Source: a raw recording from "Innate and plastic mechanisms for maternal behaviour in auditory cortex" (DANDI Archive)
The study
The authors image calcium in excitatory or inhibitory neurons of the auditory cortex of female mice while playing pure tones, recorded pup distress calls, or calls morphed to be faster or slower. They ask how much of the cortex's sensitivity to pup calls is innate, and how experience with pups and oxytocin shape it.

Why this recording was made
It is one of many, collected to compare responses before, during and after co-housing with a mother and litter. This is a baseline session of mouse NV57 (C57BL/6), a pup-naive virgin later co-housed during playback of slowed calls. Tempo-morphed pup calls (changed interval between syllables) were played; sound times are not stored, so brightening cannot be tied to a particular sound. In vivo two-photon imaging, one grey panel: a calcium indicator (type not recorded) in excitatory neurons, brighter as calcium rises with firing. The clip is 59.14 s, 232 frames about 0.26 s apart, cut from a longer recording (raw frames 459-692 of 820). A 3-frame running mean (0.8 s) and slight spatial smoothing blur fast events; contrast is fixed. Motion and bleaching are uncorrected, so shifts may be tissue movement or focus change. Scale not recorded; the view may be rotated or mirrored.

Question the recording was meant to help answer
Does calcium in excitatory neurons change during playback of tempo-morphed calls in a pup-naive female, and if so in which cells, when, and separately or together? The clip may be uneventful.

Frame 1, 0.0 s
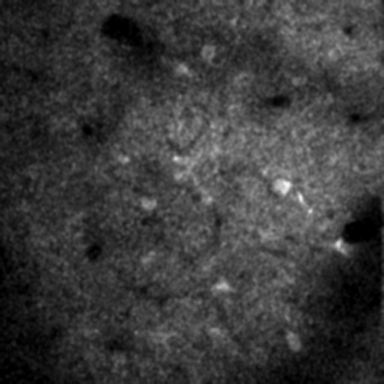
Excitatory neurons of the auditory cortex lie here in a web of their own dendrites and axons, and together they carry the calcium indicator. When such a neuron fires, voltage-gated channels admit calcium, the indicator brightens within a fraction of a second, and the signal fades over about a second or more as pumps clear the calcium. In other recordings of auditory cortex, sound typically drives a sparse subset of these cells. This session asks which ones respond to pup calls of altered tempo in a female with no pup experience, before co-housing could reshape her circuits.

At this moment most of the signal comes from diffuse neuropil, with only a scattering of cell bodies standing out. A few are faint rings, as expected when the indicator stays in the cytoplasm and out of the nucleus. One compact soma is much brighter and filled, with a short bright process beside it that may be its dendrite or belong to another cell. It could be firing, or simply hold much indicator or be unhealthy; one frame cannot separate these. The dark gaps are probably blood vessels, which contain no indicator, and a large one borders a bright cell or process. The network shows no sign of widespread synchronous activation.

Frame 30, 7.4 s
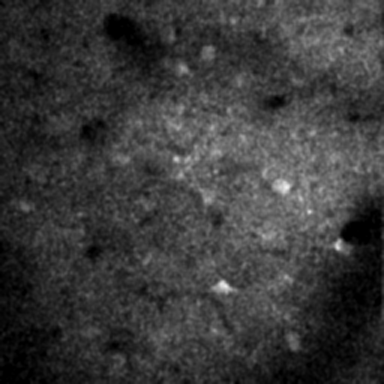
Individual excitatory neurons are firing at different times while the surrounding neuropil stays nearly steady, so activity here is sparse and staggered. The short process beside the bright soma brightens by 1.3 s and fades by 3.6 s, while the soma barely changes. This probably reflects calcium entering and being cleared from a dendrite or axon, perhaps of another cell; the steady soma looks more like high indicator content or chronically raised calcium than a burst.

A soma left of centre dims after the start, consistent with a decaying transient. The neuron beside the large vessel is bright with its process from about 1 to 2.5 s, sinks to half that brightness by 3.6 s, and is bright again from 5.4 to 6.4 s. The tissue holds its position and the vessel edge does not move through the dip, so two separate bouts of firing are likelier than one bout interrupted by movement. A neuron at the far left flashes with its process at 6.1 s and fades by 7.4 s, just as a triangular, pyramidal-like soma in the lower field brightens. These could be sound responses or spontaneous firing.

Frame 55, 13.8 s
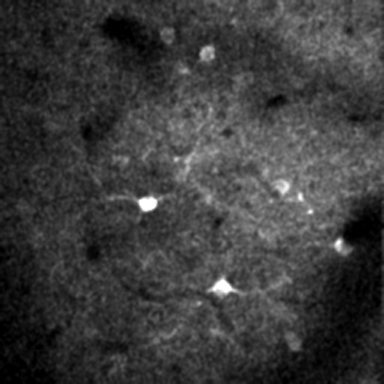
Several excitatory neurons now fire within about the same second, a shift from the staggered single-cell activity before. Between 12.8 and 13.8 s, a barely visible soma left of centre becomes the brightest cell, with thin dendrites lit on both sides. The triangular neuron, which had decayed since 7.4 s, brightens again with its lateral dendrite, and two ring-like somata near the upper vessel brighten more modestly about half a second later. The neurite beside the compact soma, which had flashed once at about 8.5–9 s, lights again with them by 13.8 s. Such a jump probably reflects bursts of spikes, with dendritic calcium entering through back-propagating spikes or synaptic input. Shared input, perhaps a call, could recruit these cells, but spontaneous co-activity is equally possible. The vessels hold position, and a slight focus change could not easily explain so large a rise.

Before this, the neuron beside the large vessel brightens with its process at 9.5 s, fades, and brightens again at 11.8–12.8 s, supporting repeated responses; it is already dimming as the group fires. A separate process flashes at about 11.5 s and is gone a second later, and a small lower-left soma brightens and fades between 11.8 and 13 s. The compact soma now shows a darker centre, making the filled, unhealthy-cell reading less likely.

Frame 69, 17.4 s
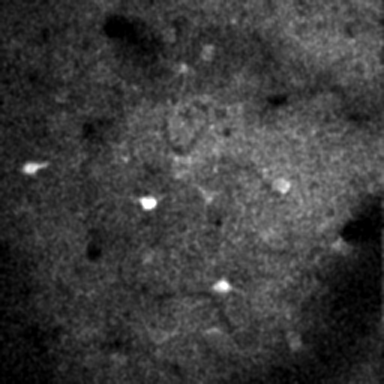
The group that fired together is now recovering at different rates, while a different neuron takes over. The two ring-like upper somata and the cell beside the large vessel fade over about 1–3 s, as expected when spiking stops and pumps clear calcium. The triangular neuron's outer dendrite fades first, becoming faint by about 15.1–15.4 s; a short stump beside the soma stays lit until about 16.9 s, and the soma shrinks steadily out of saturation over the same period. Thin dendrites probably clear calcium faster because they have more membrane per volume, though display saturation may hide early somatic decline.

The left-of-centre neuron stays bright throughout. Its dendrites fade by 15.1 s and reappear at 15.6–16.1 s as the bright area of its soma grows again, which could mean renewed spiking, but a central process returns and the tissue shifts slightly at 15.6 s, so movement is also possible. The bright spots beside the compact soma vanish by 15.1 s while that soma persists, again suggesting a separate neurite.

A neuron at the far left, a different cell from the one that flashed at 6.1 s and nearer the top of the field, is silent at 16.1 s and lights up with a short tapering process by 16.9 s. Its timing apart from the group argues against one shared drive for all active cells.

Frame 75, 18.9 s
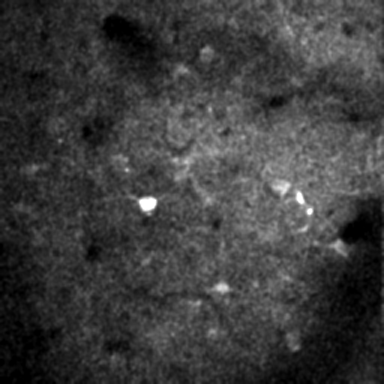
The upper far-left neuron and the triangular neuron are recovering while a neurite beside the compact soma becomes strongly active. The far-left cell and its process fade to about a third of their peak rise by 18.4 s and about a fifth by 18.9 s, consistent with a brief burst followed by calcium clearance. The triangular soma has been bright for much longer and dims more gradually, so it may have fired longer or be clearing a larger load. The left-of-centre neuron stays saturated at its core, though its bright area shrinks to a minimum at 18.4 s and grows again by 18.9 s as its thin dendrites begin to show, which would fit renewed spiking.

The neurite is faint at 18.4 s, then two bright segments and a dimmer curved stretch appear by 18.9 s. The neighbouring soma does not brighten with it, strengthening the case that the neurite belongs to another cell. The gaps could mark varicosities or a fibre weaving through the focal plane. The compact soma's outline also changes and the tissue shifts slightly, so movement may contribute, though few other structures brighten comparably. The neuron beside the large vessel and its process brighten modestly at about the same time, hinting at shared input without establishing it.

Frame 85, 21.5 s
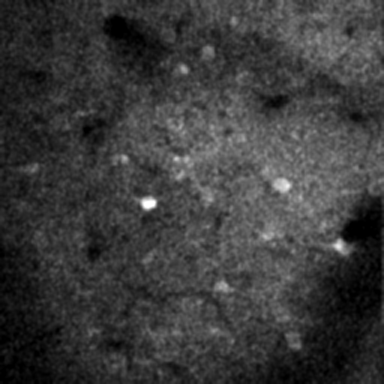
The left-of-centre neuron makes a third swell of calcium and then begins to recover, its dendrites leading the cell body down. By 19.2–19.7 s one dendrite runs from each side of its soma, the one toward the middle of the field curving up to meet the central process. The bright core of the soma peaks at about the same time. By 20.7 s the dendrites have lost about two thirds or more of their signal while the soma's saturated area is down by only about a quarter; it then shrinks to a third by 21.5 s. That order fits spike-driven calcium clearing faster from thin branches than from the cell body.

Movement offers a rival explanation for part of this. The compact soma is angular while these dendrites and the neighbouring neurite are visible, then rounds as they disappear, and the tissue shifts slightly at about 19 s. The neurite's abrupt appearance at 18.9 s is therefore weaker evidence for activity than I suggested, although its segments stay bright to about 20 s and dwindle over more than a second after the shift has reversed.

The upper far-left neuron and one ring-like upper soma brighten weakly near 20 s. The neuron beside the large vessel is dim at 19.5–20.2 s, then brightens with its process by 21.0–21.5 s. This may be another response, out of step with the fading left-of-centre cell.

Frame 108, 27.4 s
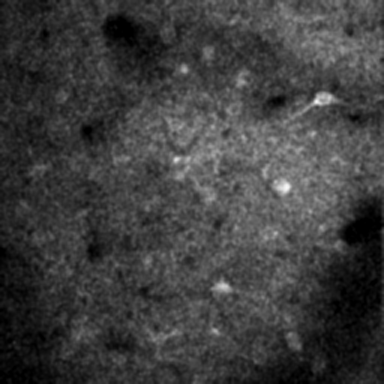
Activity passes from one excitatory neuron to the next while the neuropil stays nearly steady. The left-of-centre neuron finally recovers, leaving saturation by 22.5 s and reduced to a faint ring by 24.6 s, with only a small, brief rebound near 25.6 s. This decline over 2–3 s, after roughly 8 s of brightness, suggests that repeated spiking sustained its calcium rather than one slowly clearing burst.

The triangular neuron fires again between 23.6 and 24.6 s, its soma saturating with thin lateral dendrites lit, then dims through 27.4 s. Its former co-active partner does not follow, so their joint rise at 13.8 s does not reflect an obligatory pairing. The neuron beside the large vessel stays bright until about 25.6 s, then falls almost to background by 27.4 s, making its earlier brightening more convincing as sustained activity.

By 27.4 s a previously undetectable upper-right neuron lights up, with a dark, probably nuclear centre and tapering dendrites on both sides. Its abrupt onset probably marks a spike burst, since the vessels and compact soma show no comparable change in focus. Whether a call drove it remains unknown.

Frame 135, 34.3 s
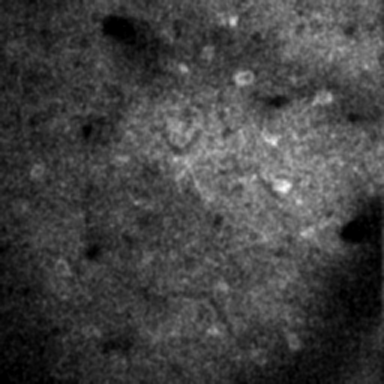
The network shifts from single neurons firing in turn to a brief rise in signal across the whole field. The upper-right neuron fires in two episodes: its soma and dendrite fade between 28.7 and 29.7 s, light up again by 30.7 s, peak near 31.2 s, then decline through 33.3 s. The vessels and compact soma hold steady across the second rise, so renewed spiking is likelier than a focus change. The triangular neuron makes a small third rise at about 28.7 s and then clears its calcium, reaching its dimmest so far by 34.3 s. The cell beside the large vessel brightens modestly at about 30 s and again at 32–33 s, only partly overlapping the upper-right cell.

Between 33.5 and 34.3 s the neuropil brightens by roughly 15% over the left, right and upper field alike, and less in the lowest part. An upper ring-like soma, small spots near the compact soma and at the top, and a fibre near the large vessel light up too, while the upper-right soma gains only slightly. Shared synaptic input, perhaps a call, or a change of arousal could raise calcium in many axons and dendrites together. The compact soma also changes outline, however, so a focus shift may contribute. The triangular and vessel-side cells do not join, which argues against uniform recruitment.

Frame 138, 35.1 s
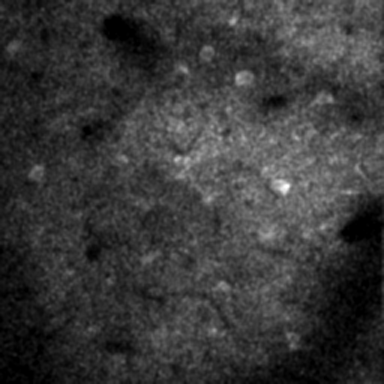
The rise in neuropil signal is over: within about 0.8 s of its peak it has returned to, or slightly below, the level before it began. If axons and dendrites shared a brief synaptic drive, calcium must have been cleared unusually quickly. A return this fast, with a slight undershoot, fits at least as well with the imaging plane moving through tissue of different brightness; in other awake cortex, axial shifts of several micrometres produce such false intensity changes (PMC7318612).

Tissue movement probably explains most of the sharper changes. The upper ring-like soma loses its dark nuclear centre and becomes an almost uniform disc by 35.1 s, as if the plane had slid from mid-nucleus toward the cytoplasm capping it. The compact soma turns angular over the same period. The bright spot above it and the fibre near the large vessel fade, while thin processes appear farther right, above that vessel, by 34.8 s. The far-left soma and the second upper ring-like soma also become clearer, but that could reflect better focus rather than spiking.

The focus caveat at 34.3 s therefore deserves more weight: the spots and fibre are weak evidence for a network-wide response. No neuron shows a convincing new burst here.

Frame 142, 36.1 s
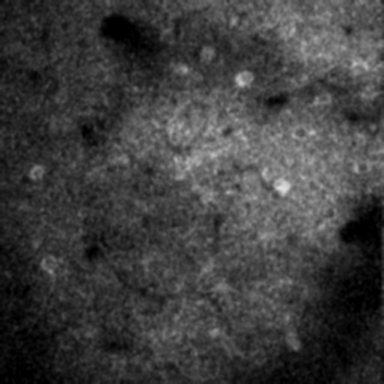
Tissue movement, rather than a wave of firing, probably explains most of this second, as the imaging plane moves through the middle of quiet excitatory neurons. Rings with dark centres emerge below the upper-right vessels and above the large vessel by 35.6–35.8 s. The far-left soma resolves from a disc into a ring, and the upper soma that had become a disc regains its dark centre, as expected when indicator-filled cytoplasm surrounds an unlabelled nucleus. The thin fibres beside the large vessel vanish as the rings sharpen. Most of these cells are scarcely brighter than the neuropil, so they are probably near resting calcium.

The neuropil does not hold steady: it sinks about 5% below its earlier level at 35.3 s and rebounds to several percent above it by 36.1 s, on both sides of the field. The upper ring-like soma, the far-left ring and a lower-left ring dim and brighten in the same rhythm, and a patch at the upper right strengthens by 36.1 s. Two pulses of shared synaptic input could do this, but cells and neuropil moving together, with a dip below the starting level between them, fits a plane sliding out and back. These rings are therefore weak evidence for calcium rises.

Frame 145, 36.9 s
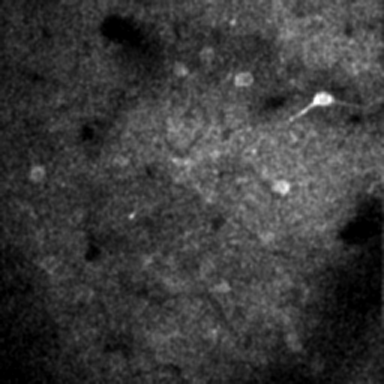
The upper-right neuron fires a strong burst, probably its third episode after those near 27.4 and 30.7 s. Its soma is only a faint ring at 36.1–36.4 s, then brightens sharply by 36.6 s and further by 36.9 s. The thicker dendrite brightens with it and the thin opposite one shows more clearly by 36.9 s, as expected if back-propagating spikes open calcium channels along the branches. The nuclear region stays darker. Because its ring was already in view, a plane shift alone cannot explain this rise; frame averaging probably blurs an even faster onset.

Meanwhile the central and right neuropil dims, so this cell's burst is not part of a continuing population rise. Shared input may be ending, but the plane also moves: the far-left ring fills in and the lower-left ring fades. A tiny spot left of centre appears by 36.6 s, perhaps an active neurite or one entering focus.

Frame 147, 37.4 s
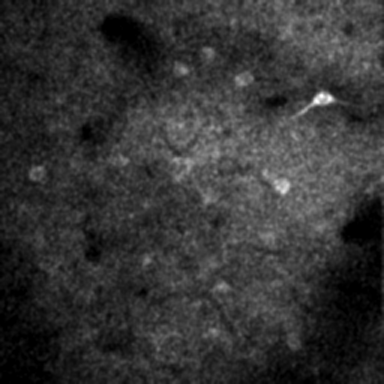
The upper-right neuron passes the peak of its burst and begins to recover. Its soma stays near saturation at 37.1 s, with the thicker dendrite traceable farther from the cell body, then dims by 37.4 s as the darker nuclear region becomes clearer. Both dendrites also weaken, the thin one most visibly, as expected if spiking has slowed and pumps are clearing calcium faster from fine branches. A small plane shift probably contributes: the far-left ring sharpens again, and a faint spot emerges beside the compact soma. Still, the upper-right soma remains far above its ring-like brightness before the burst, so the event itself stands.

No other soma joins in, but the tiny spot left of centre rises and falls with the burst: it builds from 36.4 s, is brightest at 36.9 s and is fading by 37.4 s. That smooth course over about a second is too long for a single noisy raw frame, so a short stretch of neurite carrying calcium is the better reading. A second small spot, along the line of the thicker dendrite, is lit at 36.9–37.1 s too. They may be distant branches of this neuron or processes sharing its drive, though the moving plane could also have brought them into view.

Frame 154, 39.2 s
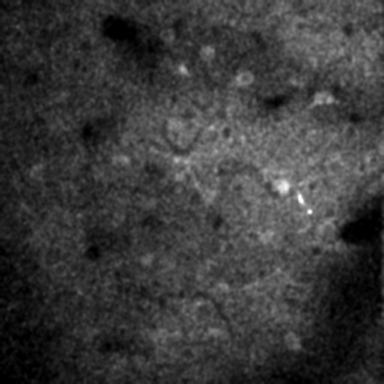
The upper-right neuron clears most of its burst calcium while a neurite beside the compact soma becomes active. The neuron dims steadily through 37.9 s and more by 38.4 s, and by 39.2 s its soma is only modestly bright with a short dendrite stump. Decay over about 2 s fits spiking that has stopped, although the plane also moves around 38.4 s: the far-left ring fades and thin central processes emerge by 38.7–38.9 s.

The neurite is barely detectable at 38.9 s, then two segments become very bright by 39.2 s while the compact soma stays steady. The plane had largely shifted before this jump, and neighbouring structures change little during it, so a rapid calcium rise is likelier than focus alone. Its resemblance to the 18.9 s event partly restores my activity reading there: probably the same fibre, from another cell, firing intermittently. Faint processes near the large vessel also appear, but could simply be entering focus.

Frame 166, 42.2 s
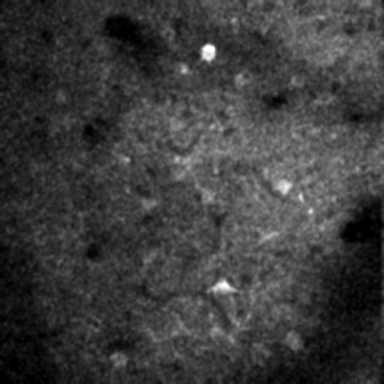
Firing passes from the neurite to two excitatory neurons in turn. The neurite peaks at about 39.7 s, with a third segment lit farther along, dims by 41.0 s, rebrightens slightly at about 41.7 s and is still above rest at 42.2 s, while the compact soma stays steady. Spread along the fibre, gradual decline and a second small rise fit calcium entry, clearance and renewed entry, strengthening the activity reading. The upper-right neuron meanwhile sinks to near background.

An upper ring-like soma brightens along its rim at 40.2 s, saturates by 40.7 s and stays bright, probably through continued spiking. The triangular neuron climbs more slowly from 41.0 to 42.2 s, its tapering lateral dendrites lighting with the soma, as if successive spikes added calcium faster than pumps removed it. Its later start argues against one synchronous trigger, though shared input with different latencies is possible. The other upper ring-like soma does not join.

Fine processes below the triangular cell, a lower-left soma and the left-of-centre soma, quiet since about 27 s, appear faintly by 42.2 s. The neuropil hardly changes, so some of this may be calcium, but a plane shift could reveal them.

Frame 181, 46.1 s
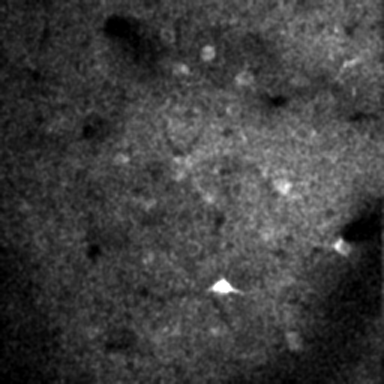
The triangular neuron fires a second, stronger burst after partly recovering from its first. Its soma dims by 43.0 s and stays moderate through 44.0 s, brightens by 44.8 s, then saturates by 45.6 s as long dendrites light up on both sides and a fainter branch appears to rise from near the soma. Such spread probably reflects back-propagating spikes admitting calcium along the branches. By 46.1 s the distal dendrites have faded while the soma remains saturated, again consistent with faster clearance from thin processes. A plane shift may affect how much dendrite is seen, but the soma's large rise is unlikely to be focus alone.

The neuron beside the large vessel emerges by 44.8 s and brightens strongly by 46.1 s, overlapping the triangular cell's burst but growing brightest after it. Shared input with different delays is possible, as is coincidence. The upper ring-like soma peaks near 42.5 s and then fades gradually to modest brightness, so recruitment remains selective. The lower-left soma brightens to about 42.8 s and decays by 44 s, and the left-of-centre neuron makes two small rises, near 42.7 and 44.5 s. These are far weaker than its earlier activity, and the second coincides with a slight tissue shift, so they may be brief firing or only a change of plane. All precede the triangular cell's saturation, so they do not clearly belong to its burst.

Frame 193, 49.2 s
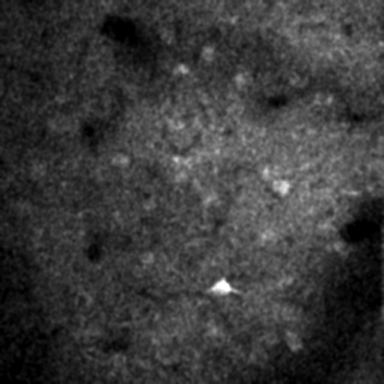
The neuron beside the large vessel finishes its burst and recovers, while the triangular neuron partly recovers and then probably fires again. The vessel-side cell is still strongly active at 46.6 s, when a thin process shows on the side away from the vessel. It then falls close to background by 48.1 s. The compact soma and the central process remain in view through this decline, so calcium clearance after spiking stops is likelier than the cell leaving focus.

The triangular soma loses calcium more slowly, shrinking out of saturation between 47.1 and 48.6 s, then brightens again by 49.2 s with its short dendrites. The vessel-side neuron stays dim this time, so their overlap at 46.1 s does not reflect obligatory coupling.

The plane probably shifts near 48.6 s, when fine processes appear around the compact soma. They are therefore weak evidence for activity, and focus could also contribute to the triangular cell's latest rise.

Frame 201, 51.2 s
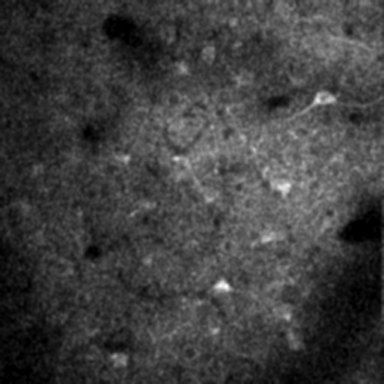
The upper-right neuron fires again about 14 s after its last burst, roughly 10 s of them spent near background, in at least its fourth episode. Its soma is a faint ring through 49.9 s and hard to see at 50.4 s. A thin line along its thicker dendrite shows at 50.9 s, then soma and both dendrites brighten together by 51.2 s around a still-dark nucleus. The compact soma had already turned angular by 50.9 s, so the plane shift mostly precedes this jump. A spike burst sending calcium into the branches is likelier than focus alone, although focus may reveal more dendrite.

The triangular neuron is recovering: its short dendrite fades by about 50.2 s, and its soma shrinks and dims by 51.2 s. The two cells again fire out of step, so any shared input does not recruit them equally.

Several fine processes, including a long fibre at the upper right, emerge by 50.9–51.2 s, probably revealed by the shift. The lower-left soma is less clear-cut: it starts to brighten at 50.7 s, before the neuropil changes, and it rose in the same way near 12 s when the tissue was still and stayed dark through the larger shift of 34–37 s. Brief firing therefore explains it at least as well as focus.

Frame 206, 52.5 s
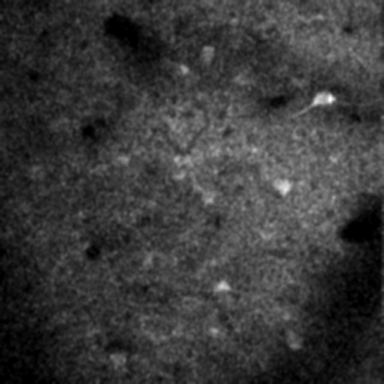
The upper-right neuron reaches the peak of its burst and starts to clear calcium. Its soma brightens through 51.5 s and saturates by 51.7 s, so probable spiking continued for about half a second after onset. The thicker dendrite lights farther out at 51.5–51.7 s, with a faint line leading on to a bright spot. The same spot lit during the 36.9 s burst, which supports a distal stretch of this branch filled by back-propagating spikes. The tiny neurite left of centre also peaks at 51.7 s, as it did in that burst and weakly near 31 s; it may be another branch of the cell or a process sharing its drive. By 52.5 s both dendrites have faded while the soma is still bright, the same order of clearance as in its earlier bursts.

The neuropil rises by around a tenth across the field at 51.5–51.7 s and falls back by 52.2–52.5 s, and the compact soma rounds by about 52.0 s as the long fibre and fine processes fade. A plane shift explains this best, though a brief shared input could add to it, and it probably exaggerates the dendrites and small spots. The lower-left soma does not follow: it drops before the neuropil peaks and then lingers. The triangular neuron keeps dimming, and no other soma convincingly joins the burst.

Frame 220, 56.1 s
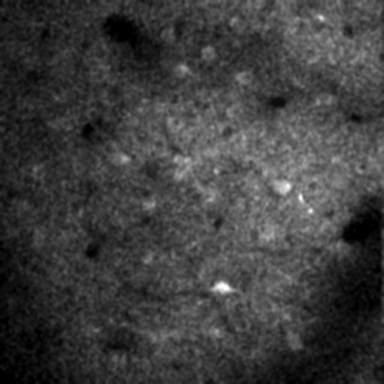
Activity passes from the upper-right neuron to the triangular neuron, then probably to the neurite beside the compact soma. The upper-right cell clears most of its calcium by 53.8 s and is a faint ring by 54.3 s, so its spiking had probably stopped by about 52.5 s. The triangular neuron stays moderate until 53.8 s, then saturates by 54.3 s with dendrites lit on both sides. The steady compact soma makes a spike burst likelier than focus. Its soma is still saturated at 54.8 s, then shrinks and dims through 56.1 s as the dendrites shorten, consistent with clearance after spiking slows. The two cells again fire in succession rather than together.

By 56.1 s the neurite shows two bright segments that were absent at 55.6 s, in the same arrangement as before, so the same fibre has probably fired again. However, the compact soma rounds and several rings sharpen at the same time, so a plane shift may contribute. The bright spot at the upper right carries the same uncertainty.

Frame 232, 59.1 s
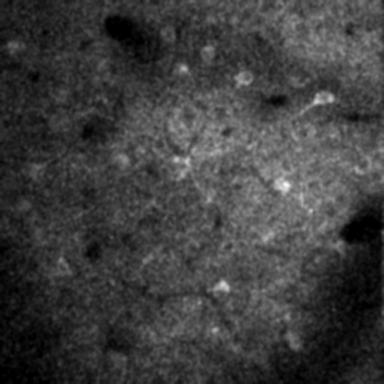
Firing moves on again, from the neurite to a brief group of cells and then probably to the upper-right neuron. The neurite is brightest at 56.3–56.6 s and largely faded by 57.1 s, faster than its earlier decays. The distant upper-right spot fades with it, so either brief co-activity or a plane shift could explain both.

By 57.6 s three separate cells are active within about half a second. The lower far-left neuron that flashed at 6.1 s brightens weakly again at 57.3–57.6 s, a small, previously inconspicuous lower-right soma rises steeply to peak at 57.9 s, and the neuron beside the large vessel lights up, showing its process more clearly at 58.1 s. The far-left cell is back to rest by 58.1 s and the other two fade by 59.1 s, consistent with overlapping bursts, while the triangular neuron keeps clearing calcium. Shared input could link cells this far apart, but so could chance.

The upper-right soma and thicker dendrite brighten by 58.6 s around a dark nucleus. Rings, a lower-left ring and central processes emerge too, so focus contributes, but its larger rise suggests a modest fifth episode. The neurite beside the compact soma begins to brighten again at 59.1 s.

Across the clip, repeated, mostly staggered firing recurs in a few neurons; whether calls drove it cannot be determined.

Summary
Excitatory neurons in this patch of auditory cortex fire sparsely and mostly in turn. Spikes admit calcium that brightens the soma and often the dendrites, and pumps then clear it, usually over 1–3 s. At 13–14 s several cells and a neurite rose within about a second, led by the left-of-centre and triangular neurons; the left-of-centre cell stayed bright until about 22 s. The triangular neuron rose repeatedly (about 7, 14, 24, 42, 45–46 and 54 s, probably also 49 s, weakly at 29 s). The upper-right neuron was silent until about 27 s, then fired near 27, 31, 36.9 and 51 s, with a modest, less certain episode at 58.6 s. The neuron beside the large vessel brightened many times, mostly in the first 26 s and again at 46 and 58 s. Two different far-left cells flashed, one at 6 s (weakly again at 57.5 s), the other at 17 s. Thin dendrites usually dimmed before their somata. The neuropil was steady apart from brief field-wide swings: up at 34.3 and 36.1 s with a dip between them, down to a trough near 37.6 s, and up again near 51.6 s. A plane shift could explain these. The tissue moved only slightly sideways, but changes of plane repeatedly revealed or hid rings and fine processes, so those appearances are weak evidence for activity.

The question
The movie answers this partly. Calcium clearly changes in a few excitatory neurons during the playback session: the left-of-centre cell (13.8 to about 22 s), the upper-right cell (36.9 s), the triangular and vessel-side cells (46.1 s), and one upper ring-like soma (from 40.2 s, clearing by about 47 s). Most visible somata show no convincing change, in line with the sparse activity recorded in awake rat auditory cortex (PMC2214813). Firing is mainly separate. The best candidate for joint recruitment is 13.8 s, with a smaller trio at 57.6 s; the overlap at 46.1 s was not repeated when the triangular cell brightened again at 49.2 s. Whether calls, or their tempo, drove any of this cannot be determined, because sound times are missing and spontaneous firing would look similar. One baseline clip cannot show what is innate either.

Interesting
1. The left-of-centre neuron held high calcium for about 8 s in three swells (near 14, 16 and 20 s), its dendrites lighting with each, then cleared it in 2–3 s. This suggests repeated bursts rather than one slow decay, perhaps a persistent response or an up-state. In other mice, prolonged bursts to a sound appeared in about 5% of auditory cortex neurons after training and were largely absent before it (PMC7459331), so such an event in a naive female would be worth explaining. I am fairly confident of the prolonged elevation, less of its cause, because saturation hides its structure and slight movement accompanies the later swells. Cell-attached recording with imaging, with and without sound, would test it.

2. A neurite beside the compact soma brightened near 1–2, 8.8, 14, 19, 39.7 and 56.4 s without that soma, while two small neurite spots lit with the upper-right cell's bursts at 36.9 and 51.7 s. The first may be another cell's dendrite or axon, active independently; the spots may be distant branches of the upper-right cell. I am moderately confident of the first, strongest at 39.2 s, and less of the spots, since focus shifts accompany them. Volumetric imaging and single-cell fills would trace the parents and show whether the signals are local or spike-driven.

3. A few neurons account for most bursts, and the upper-right cell joined only after 27 s. In another baseline clip of the same mouse and field, the triangular cell again dominates while the upper-right cell stays silent. The triangular cell may be unusually excitable, and the upper-right one tuned to particular sounds or active only in some brain states. I am confident they burst repeatedly, not why. Time-stamped playback with silent blocks, tracking the same cells across days, would separate these.

